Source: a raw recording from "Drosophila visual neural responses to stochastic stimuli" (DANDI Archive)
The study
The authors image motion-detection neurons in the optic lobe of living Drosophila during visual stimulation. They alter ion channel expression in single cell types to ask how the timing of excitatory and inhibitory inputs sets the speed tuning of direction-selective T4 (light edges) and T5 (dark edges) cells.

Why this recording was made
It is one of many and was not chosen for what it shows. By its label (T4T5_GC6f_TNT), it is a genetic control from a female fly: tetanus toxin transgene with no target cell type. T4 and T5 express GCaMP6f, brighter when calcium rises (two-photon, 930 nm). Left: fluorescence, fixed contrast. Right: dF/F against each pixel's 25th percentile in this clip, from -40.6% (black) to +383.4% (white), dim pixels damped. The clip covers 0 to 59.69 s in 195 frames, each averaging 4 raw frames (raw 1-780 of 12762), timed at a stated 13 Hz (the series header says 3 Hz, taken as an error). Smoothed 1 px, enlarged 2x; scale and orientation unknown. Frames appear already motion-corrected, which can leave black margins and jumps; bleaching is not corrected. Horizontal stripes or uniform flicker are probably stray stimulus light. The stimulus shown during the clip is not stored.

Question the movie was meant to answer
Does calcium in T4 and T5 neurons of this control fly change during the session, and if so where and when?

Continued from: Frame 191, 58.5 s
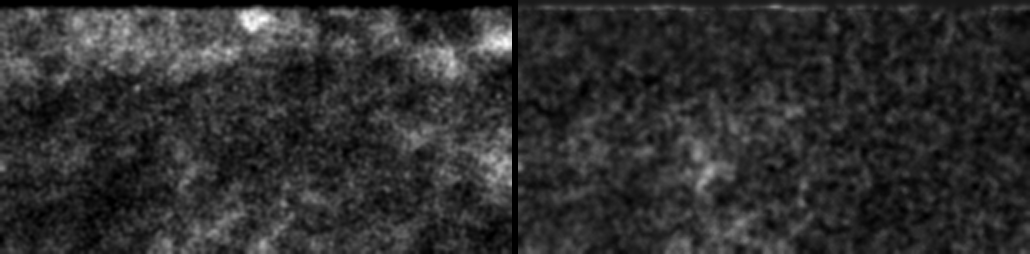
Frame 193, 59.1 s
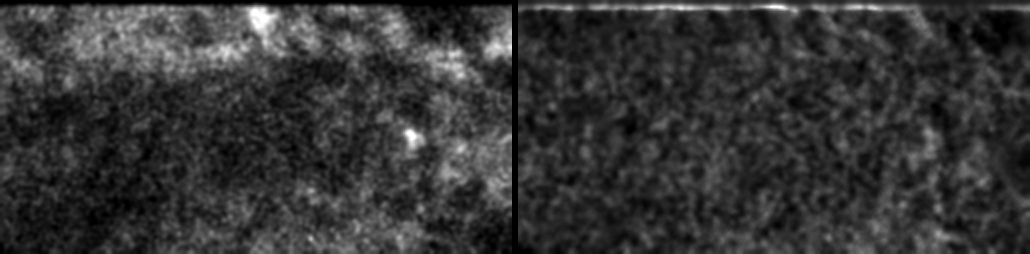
Calcium activity passes from the dim zone to the T4/T5 processes nearer the second labelled region, so the weak rise that began near 57 s is moving on rather than simply dying out. The bent strand in the dim zone is a smaller haze at 58.8 s and has lost more than half its signal by 59.1 s, while short strands toward the field edge opposite the band last slightly longer. Poorly driven cells would clear a small calcium load this fast.

At 59.1 s a bouton-sized spot on the neurite near the side-edge region becomes very bright in raw fluorescence, nearly double its resting level, and processes at the nearby field edge and in the side-edge region rise with it. Dark partners and oblique streaks show a sideways tissue displacement, which makes the neurite's relative rise look modest. Displacement alone is an unlikely cause, because the spot and its surroundings exceed anything they show at rest once the shift is allowed for. The same neurite joined late in the sequences near 9 and 34 s, so these cells were probably driven in the same order again, as a repeated edge would cause. Most of the bright band remains at rest.

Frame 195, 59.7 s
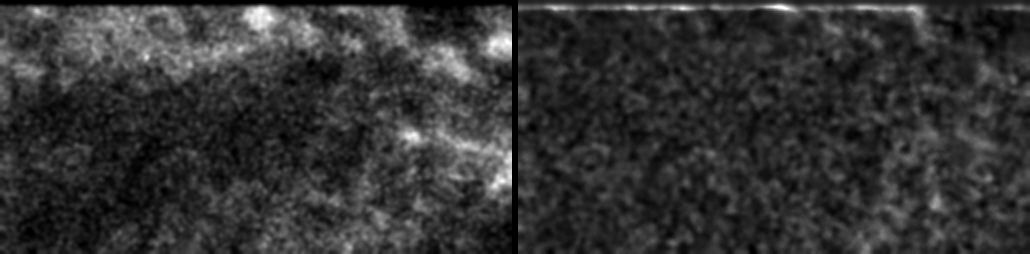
The T4/T5 processes around the neurite, in the side-edge region and at the field edge opposite the band, reach their calcium peak at 59.4 s and are only partly cleared when the clip ends. The neurite's bouton is about double its resting fluorescence at 59.4 s and still raised by about 75% at 59.7 s; the field-edge group is up by more than 100%, then nearly 90%. A thin process running from the bouton toward the side edge is bright at 59.7 s. Oblique streaks along the band's end show a sideways tissue shift, which breaks up the relative signal, but the increase is larger than displacement of resting GCaMP6f would give. The dim-zone sites where this episode began are now close to rest.

Over the whole minute, calcium rose in brief regional episodes at about 7–10, 32–35 and 57–60 s, each spreading from the side edge and the zone that was dim at rest toward the second labelled region. Most of the bright band gave no convincing response. Successive recruitment in a repeated order fits direction-selective cells driven locally by moving edges; without the stimulus record the edge itself is inferred.

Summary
T4 and T5 neurons compare delayed excitatory and inhibitory inputs, depolarize to motion in their preferred direction and admit calcium, which brightens GCaMP6f. In this minute their processes stayed mostly near rest, with three travelling calcium episodes. The first began at 7.4 s at the side edge farthest from the second labelled region, filled a strip of the dim zone by 8.3 s, reached a compact bouton group at 9.2 s and a neurite at 9.5 s, and ended in the far corner at 10.2 s. A stronger one began near the bright band at 32.0 s, formed an arc by 32.3 s, passed through the same bouton group at 32.9 s and neurite at 33.8 s, and faded by about 35.4 s. A weaker third began at 57.2 s, reached the neurite at 59.1–59.4 s and was still clearing at the end. Smaller local rises came at 13.5 and 22.2–24 s. Recruitment in the same general order fits edges crossing neighbouring receptive fields. Most of the bright band, probably neuropil rich in resting GCaMP6f, showed no convincing response.

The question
Yes, calcium changes in this control. The clearest rises, in both raw fluorescence and dF/F, are at 7.4–10.2 s and 32.0–34.5 s, in the dim zone, along the field edge opposite the band and toward the second labelled region. The frame at 32.9 s shows bouton-sized spots far above noise; that at 48.9 s shows resting levels. The rise at 57.2–59.7 s is weaker but follows a similar course and remains once tissue displacement is allowed for. The rises at 13.5 and 22.2–24 s are convincing but local; those at 35.7, 39.1–40.6 and 46.8 s are weak candidates. Four other control flies also responded mainly at about 8–13 and 33–36 s, more alike across the five flies than random timing would give (p about 0.0004). That makes a shared visual stimulus much likelier than spontaneous activity, although this fly leads the others by 1–3 s and the stimulus is not stored. T4 cannot be separated from T5, and only the first minute of the session is shown.

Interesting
1. The three episodes are about 24–26 s apart, and sites active in the first two peak in a similar order. A repeating cycle of moving edges would explain this; in another laboratory's T4/T5 recordings, sessions open with light and dark edges moving in four directions (PMC13211874). Confidence is good for the order in the first two, lower for the weak third. The stimulus log and the remaining raw frames would test it.

2. The strongest responses arise where resting GCaMP6f is low, while most of the bright band stays quiet. Only its side-edge end brightened, by about 40% after the first two episodes, and relaxed over several seconds. The band could belong to a layer with another preferred direction, or its high baseline could hide small rises; the slow signal could be a large calcium load or a slight focal change. The contrast is clear; its cause is a guess. Edges of both polarities in four directions, with a structural marker for layers, would separate these.

3. The tissue is displaced during all three episodes, and each time calcium rises first, by roughly 0.3–2 s. The fly may be moving in response to what it sees, although displacement also occurs in quiet periods. Confidence is low with three events. A calcium-insensitive red marker for registration, with behaviour tracking, would tell.

